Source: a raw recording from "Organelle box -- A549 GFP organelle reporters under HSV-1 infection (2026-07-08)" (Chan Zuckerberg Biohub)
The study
Live A549 human lung adenocarcinoma cells, each well carrying one GFP-tagged organelle marker (SEC61B, TOMM20, TOMM70, PEX3 or ATP1B3), are filmed uninfected or with mCherry-tagged herpes simplex virus 1 (HSV-1) at MOI 3, on a spinning-disk confocal.

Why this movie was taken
It is one of 32 infected fields (wells B3, C3) with the TOMM70 marker; 18 uninfected fields (A3, D3) are the control. It was not chosen for what it shows and may be uneventful. Four panels of one field: top left, GFP-TOMM70 (mitochondrial outer membrane), a maximum projection that may not span the cells' whole depth; top right, label-free phase reconstructed from brightfield, one plane; bottom left, the virus's mCherry, which fills infected cells, one plane; bottom right, Hoechst (DNA), one plane. Seven frames at 0, 3, 6, 9, 12, 15 and 18 h after virus was added; 0.351 µm per pixel. Fluorescence is shown at gamma 0.7 with fixed contrast; the brightest parts can saturate. Bleaching, drift and focus are uncorrected. Cells can move, divide or detach unseen between frames. Fields of one well may overlap and are not independent replicates.

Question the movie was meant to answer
What, if anything, changes in the mitochondrial marker, cell shape, viral mCherry signal and nuclear DNA stain over 18 h after HSV-1 is added, and when, compared with uninfected wells?

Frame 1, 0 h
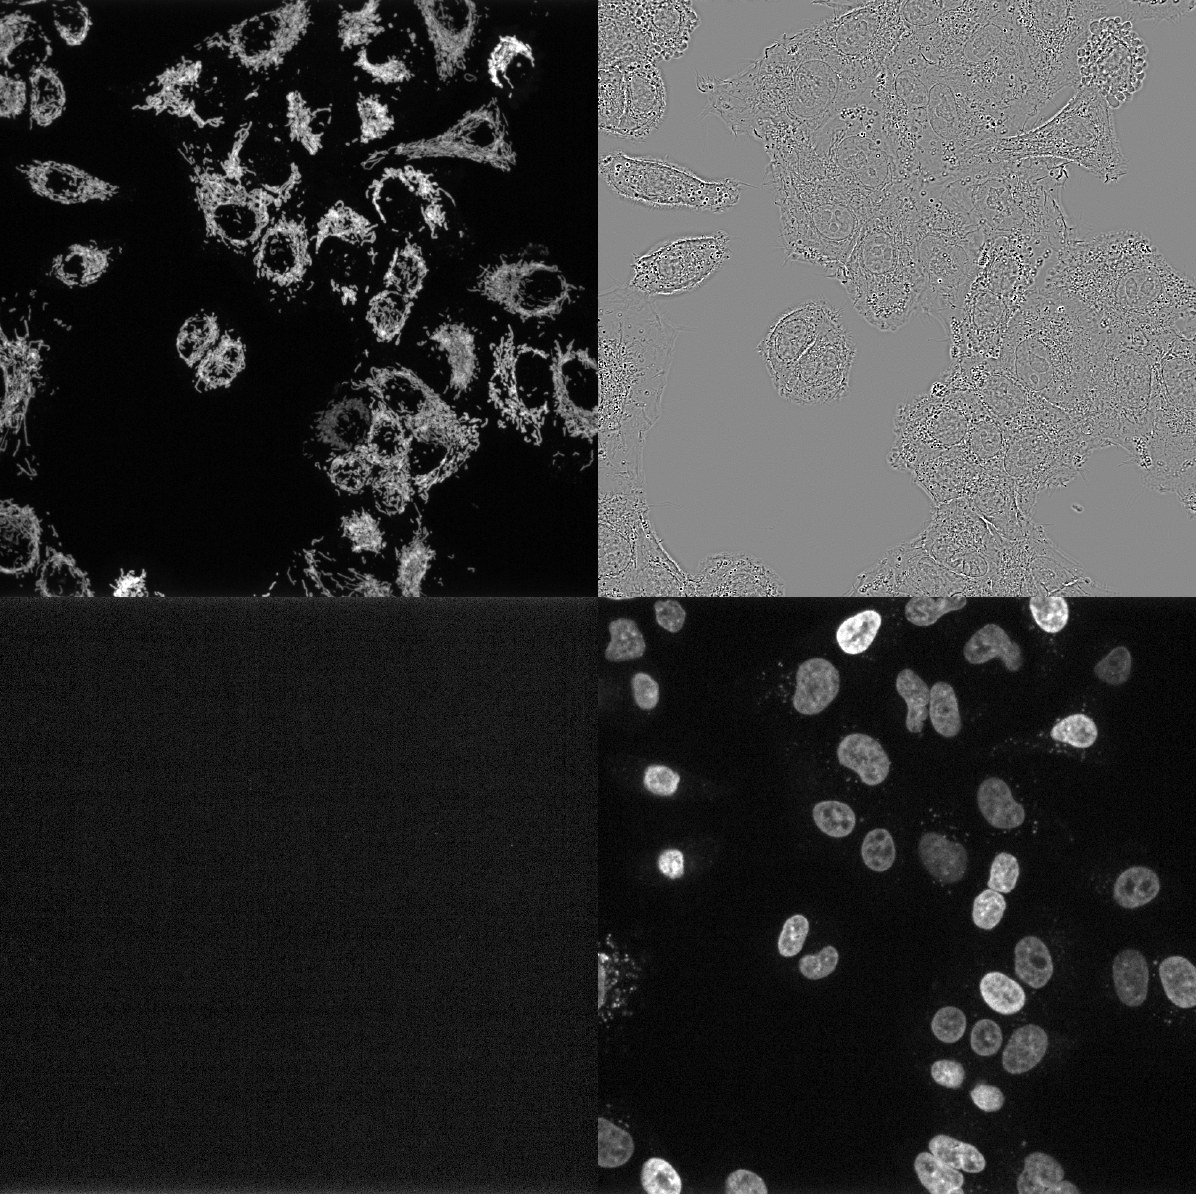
These A549 cells are lung epithelial tumour cells that grow as flat, adherent islands, and each carries a mitochondrial network marked by GFP-TOMM70, an outer-membrane receptor that helps hand cytosolic precursor proteins to the import machinery. HSV-1 is known to enter by membrane fusion, send its capsid along microtubules to a nuclear pore, and transcribe and replicate its DNA in the nucleus. The mCherry should therefore report viral gene expression, and the film asks whether mitochondria, cell shape and host chromatin change along with it.

At 0 h the cells show no sign of infection: mCherry is at background everywhere, as expected before viral genes are expressed, though this cannot show whether particles have already bound. Most cells are spread in cohesive patches, with thread-like mitochondria wrapped around the nucleus and reaching toward the periphery. Their nuclei are smooth ovals or beans with nucleoli excluding Hoechst, so chromatin looks like ordinary interphase.

The population is already mixed. A few isolated cells are compact with small, bright nuclei, one cell has much weaker TOMM70, and one is rounded and covered in blebs, its TOMM70-bright mitochondria packed into a crescent. Blebbing can be a reversible burst of cortical contraction, and similarly blebbed cells occur in an uninfected well at 0 h, so this cell need not be dying. Such cells predate any viral effect and should not be credited to HSV-1 later.

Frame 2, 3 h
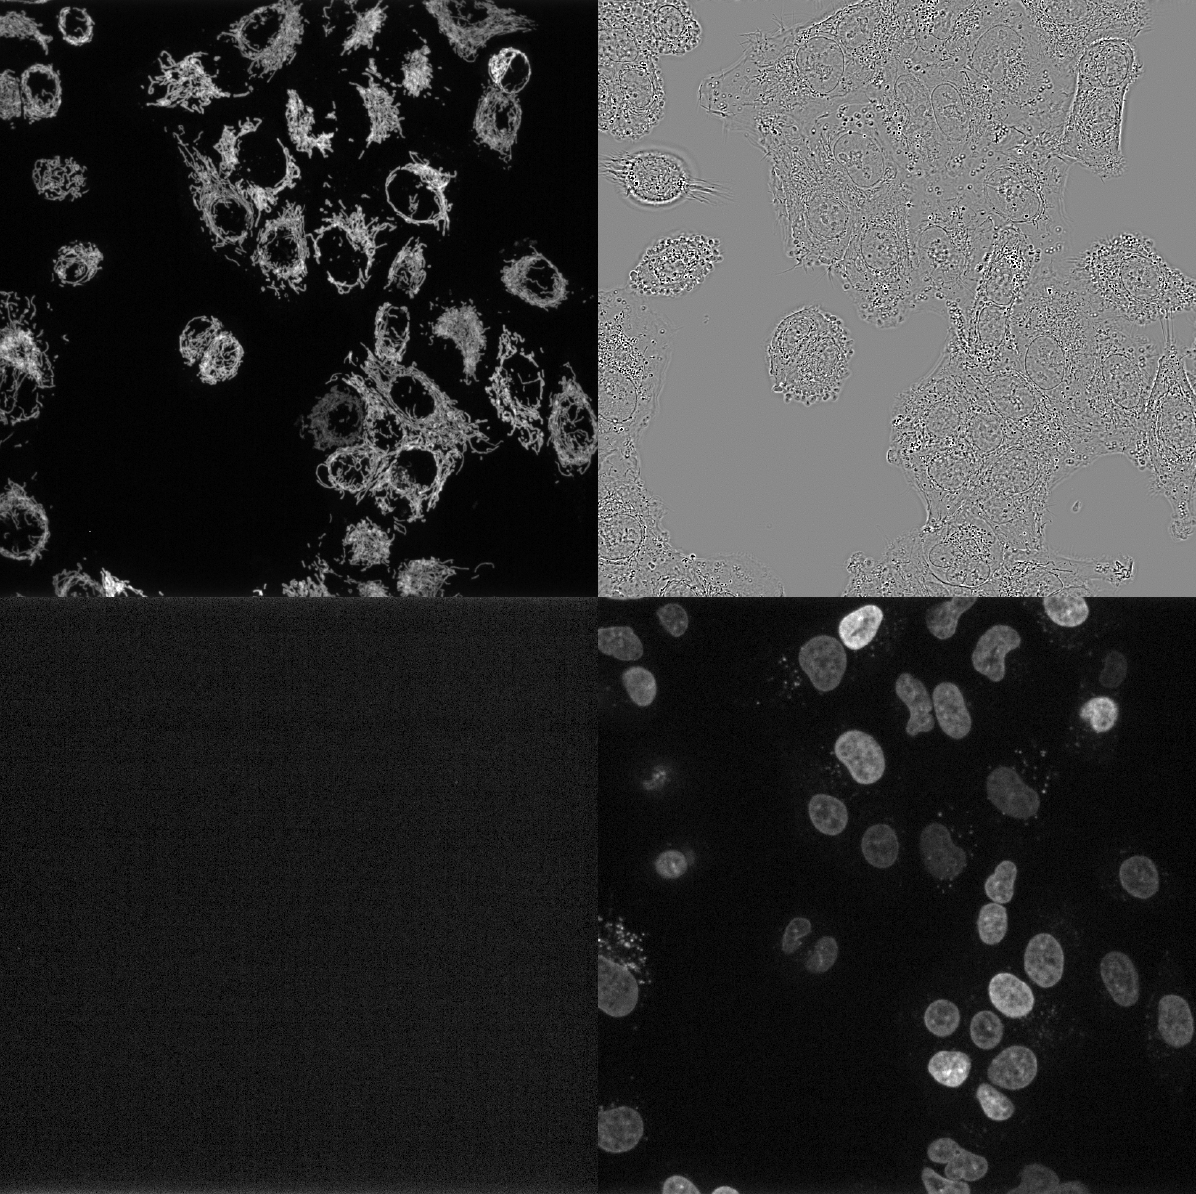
Mitochondria are the first organelle to change: their threads have lengthened and joined into longer networks around the nucleus, with fewer free ends than at 0 h. Two other infected fields do the same, while three uninfected fields show little or no such shift, so this probably reflects early infection rather than handling. Elongated, branched mitochondria are known from HSV-1-infected U2OS cells (PMC9262197). Viral gene expression itself is still not detectable: mCherry stays at background in every cell, so entry may have happened with too little reporter made to see.

The cells are also changing shape. One isolated spindle-shaped cell has rounded up on retraction fibres, with dispersed mitochondria and faint, irregular Hoechst clumps; it is probably entering mitosis, though one DNA plane cannot prove it. At the right edge of the island, cells have pulled in and gaps have opened. Uninfected islands spread over these hours, which hints at an early viral effect, though motility could still explain it. The blebbed cell has become smooth while the compact cell and an isolated apposed pair newly bleb, so blebbing here comes and goes.

Several nuclei are dimmer with fainter nucleolar gaps. Hoechst also dims in uninfected wells, so this is not yet viral chromatin remodelling.

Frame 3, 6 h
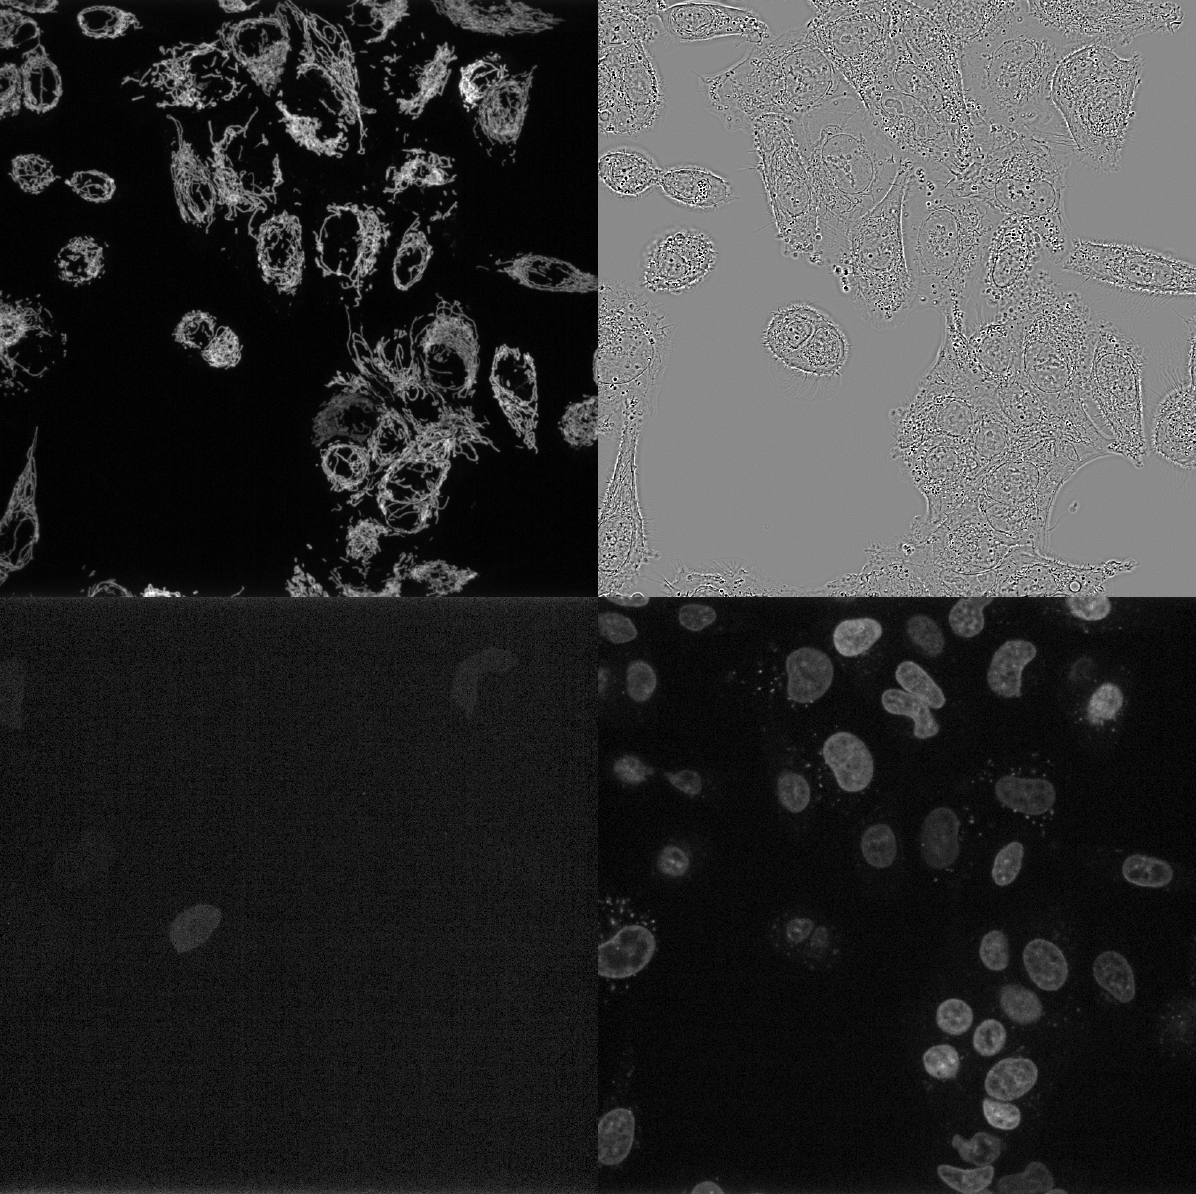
HSV-1 gene expression has now crossed the detection threshold in a few cells. mCherry is clearest in one member of an isolated apposed pair, while its partner is still at background; it is weaker in the compact cell nearby, in one at the left edge, and in the crescent-shaped, TOMM70-bright cell at the island's upper right, the one that was blebbed at 0 h. The uneven onset at MOI 3 probably reflects differences in particle dose and in how quickly genomes became active; negative cells may still be infected.

Indeed, host chromatin is already shifting where reporter is almost absent: the large left-edge cell and an elongated cell at the right edge have nuclei with a Hoechst rim and a darker interior. Expanding viral replication compartments are known to push chromatin outward (PMC6832731), so replication probably runs ahead of visible mCherry here. The apposed pair's small nuclei are dim and uneven, which is harder to read.

Mitochondria are long threads in most cells, longer than at 0 h, so reporter onset precedes any network collapse.

The rounded cell has divided, supporting the mitosis guess: two mCherry-negative daughters, each with a nucleus and mitochondria, remain joined by a thin bridge. Several negative cells have narrowed, including one at the lower left drawn into a spindle; uninfected islands keep spreading instead, so early infection is a plausible cause alongside motility.

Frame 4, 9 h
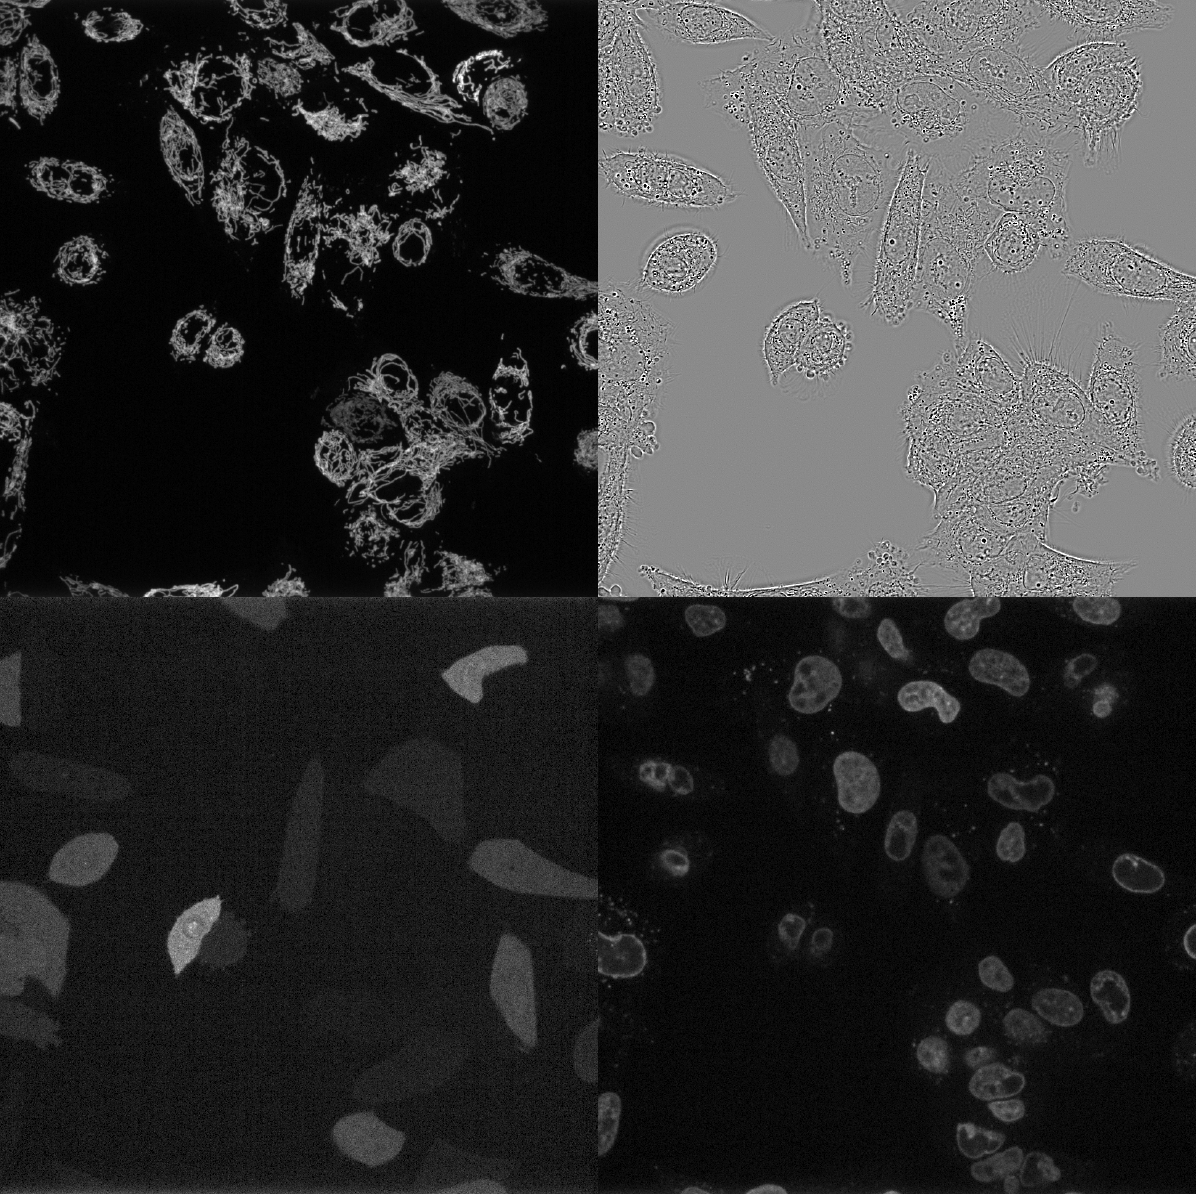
HSV-1 gene expression has spread from a few cells to roughly half the field, at very different levels, which fits asynchronous genome activation more than a uniform start. Host chromatin changes with it: more cells, at the left edge, the right edge and the lower island, have nuclei with a Hoechst rim and a dark interior, while some mCherry-negative nuclei stay evenly stained. This probably reflects growing viral replication compartments pushing chromatin outward, as known for HSV-1, though they are not labelled here.

In the apposed pair one cell is strongly mCherry-positive, with brighter spots inside its chromatin rim; the other is faint and blebbing, yet its nucleus already has a rim. The bridged daughters now lie in one spindle-shaped outline with uniform weak mCherry, suggesting failed cytokinesis or re-fusion. In the upper island a weakly positive cell still meets its negative neighbour at a sharp border.

Mitochondria remain mostly threads, with shorter pieces in some positive cells. Cells bordering the island gap have retracted, leaving long fibres, although mCherry there is near background. Cells now cover less of the field than at 3 h, whereas uninfected cells cover more, so retraction is probably an infection effect that can precede visible reporter.

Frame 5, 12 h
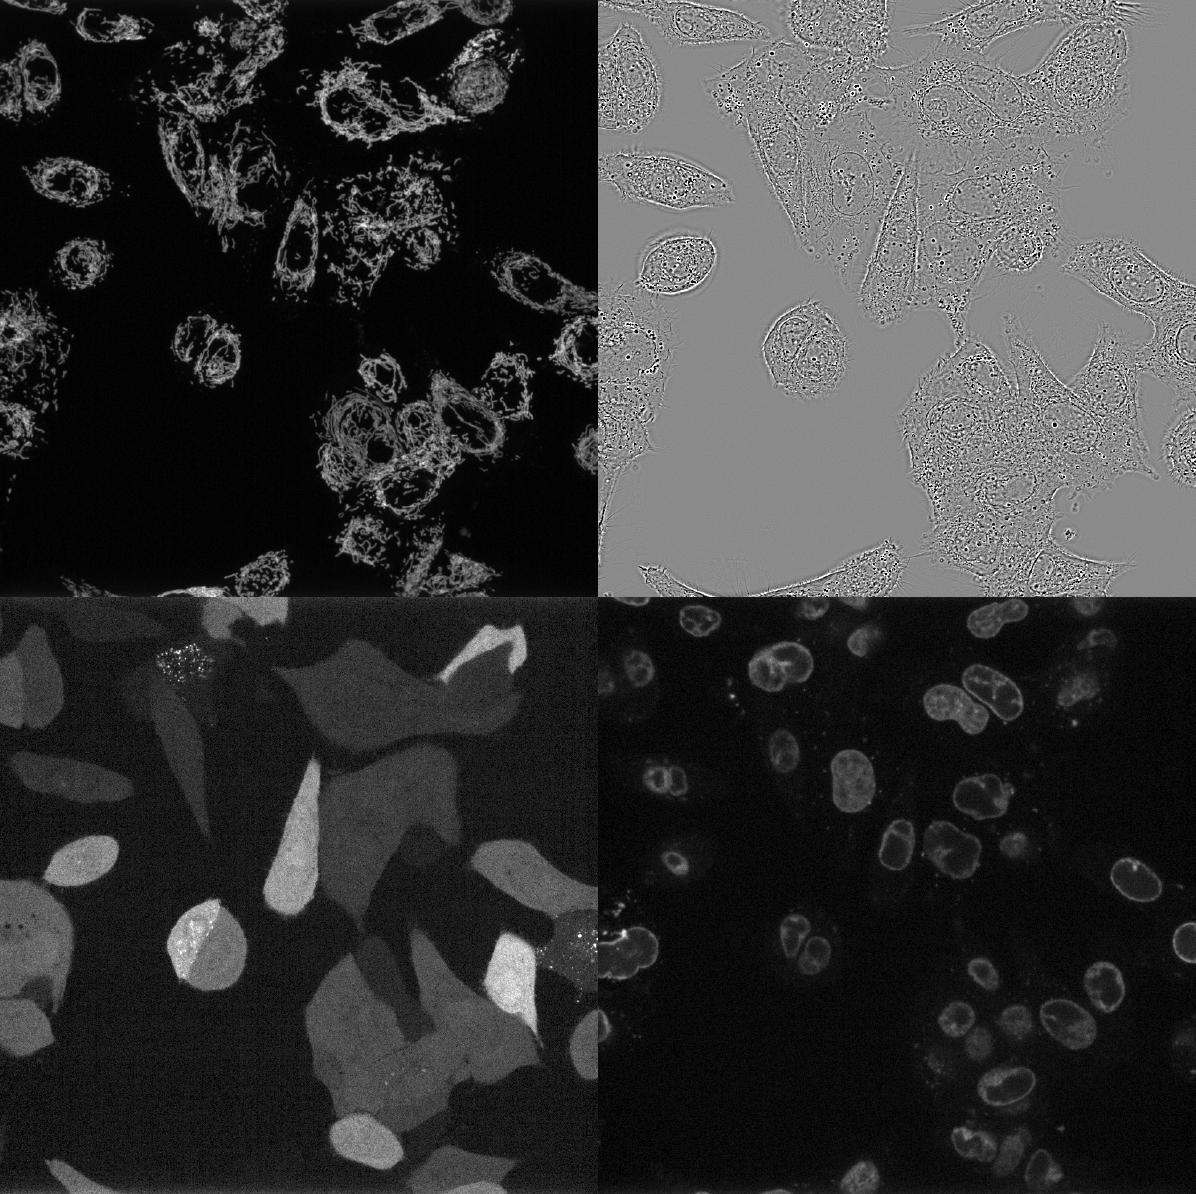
HSV-1-infected cells now appear to be fusing. In the upper island, the weakly positive cell and the negative neighbour that met at a sharp border at 9 h share one even mCherry level around both nuclei, with no border between them. Just above, two nuclei from separate cells lie side by side inside one mitochondrial ring and one uniform mCherry outline. In the lower island, the weak-TOMM70 cell has given way to mitochondria about 1.7 times brighter that also surround a second nucleus, as expected if two cells mixed contents. HSV-1 envelope glycoproteins can drive such cell-cell fusion (PMC10892784); no membrane marker confirms it here.

Reporter reaches nearly all cells, though the rise is uneven: the narrow upper-island cell becomes strong, while the spindle holding the daughter nuclei brightens but stays weak. More island nuclei show a Hoechst rim, strengthening the replication-compartment reading.

In the apposed pair, the fainter cell has brightened and lost its blebs; mCherry puncta fill its partner's nucleus and line their shared border. A cell near the top of the island, with little diffuse mCherry, carries a cluster of fine puncta inside its Hoechst rim, so nuclear viral assembly or aggregated reporter is likelier than uptake.

Mitochondria are shorter and more scattered in several large positive cells, but threads persist in others. Cells around the island gap have re-spread while turning positive.

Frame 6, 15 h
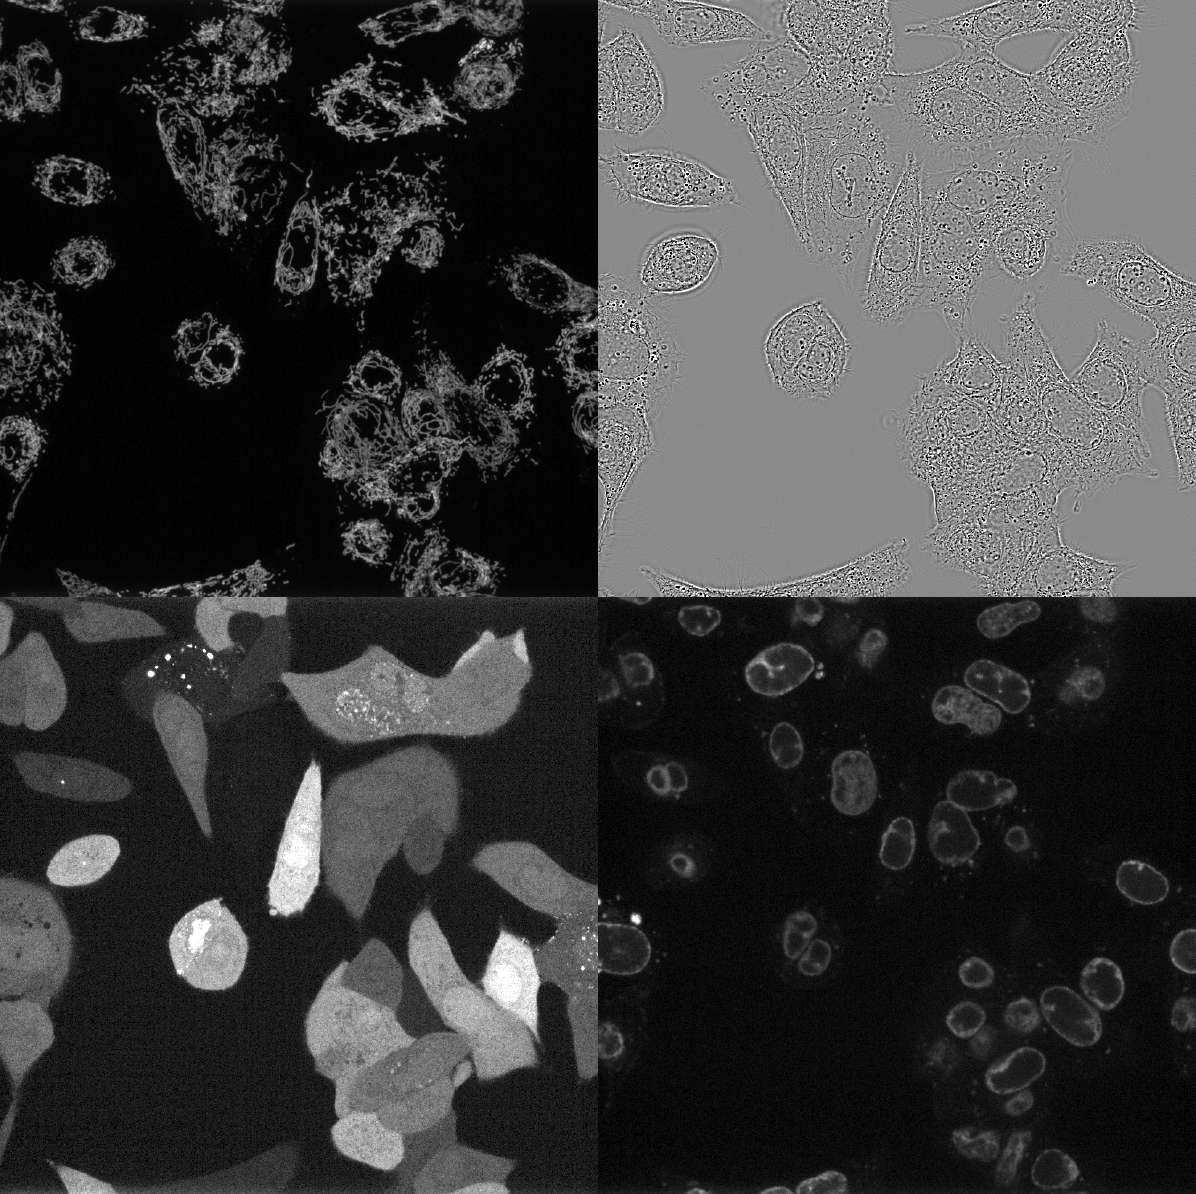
HSV-1 gene expression keeps building in cells already infected: mCherry rises markedly in the upper island and much of the lower island, while the spindle with the daughter nuclei stays weak. The nuclear area stands out in the narrow cell and its bright counterpart at the lower island's edge, suggesting reporter accumulation there. The two apparently fused upper-island cells keep an equal mCherry level as it doubles, and their nuclei now touch, which supports a shared cytoplasm.

In the other binucleate upper-island cell, new mCherry granules lie over both nuclei, one with a clear chromatin rim and one more evenly stained. In the cell with little diffuse mCherry, fine nuclear puncta have given way to some larger spots at and inside the Hoechst rim. Viral assembly sites or aggregates of tagged protein fit this position better than endosomes; a badly tagged capsid protein is known to clump in HSV-1 nuclei (PMC3432071), but which protein carries mCherry here is not known.

The apposed pair has nearly equal mCherry, yet puncta still trace part of the border and the mitochondria stay separate, so the fainter cell has probably just caught up.

More nuclei show Hoechst rims, while one large island nucleus, in a cell with only a trace of mCherry, remains more evenly stained. Mitochondria are still short and scattered in spread cells but threadlike in compact ones; most cells stay attached.

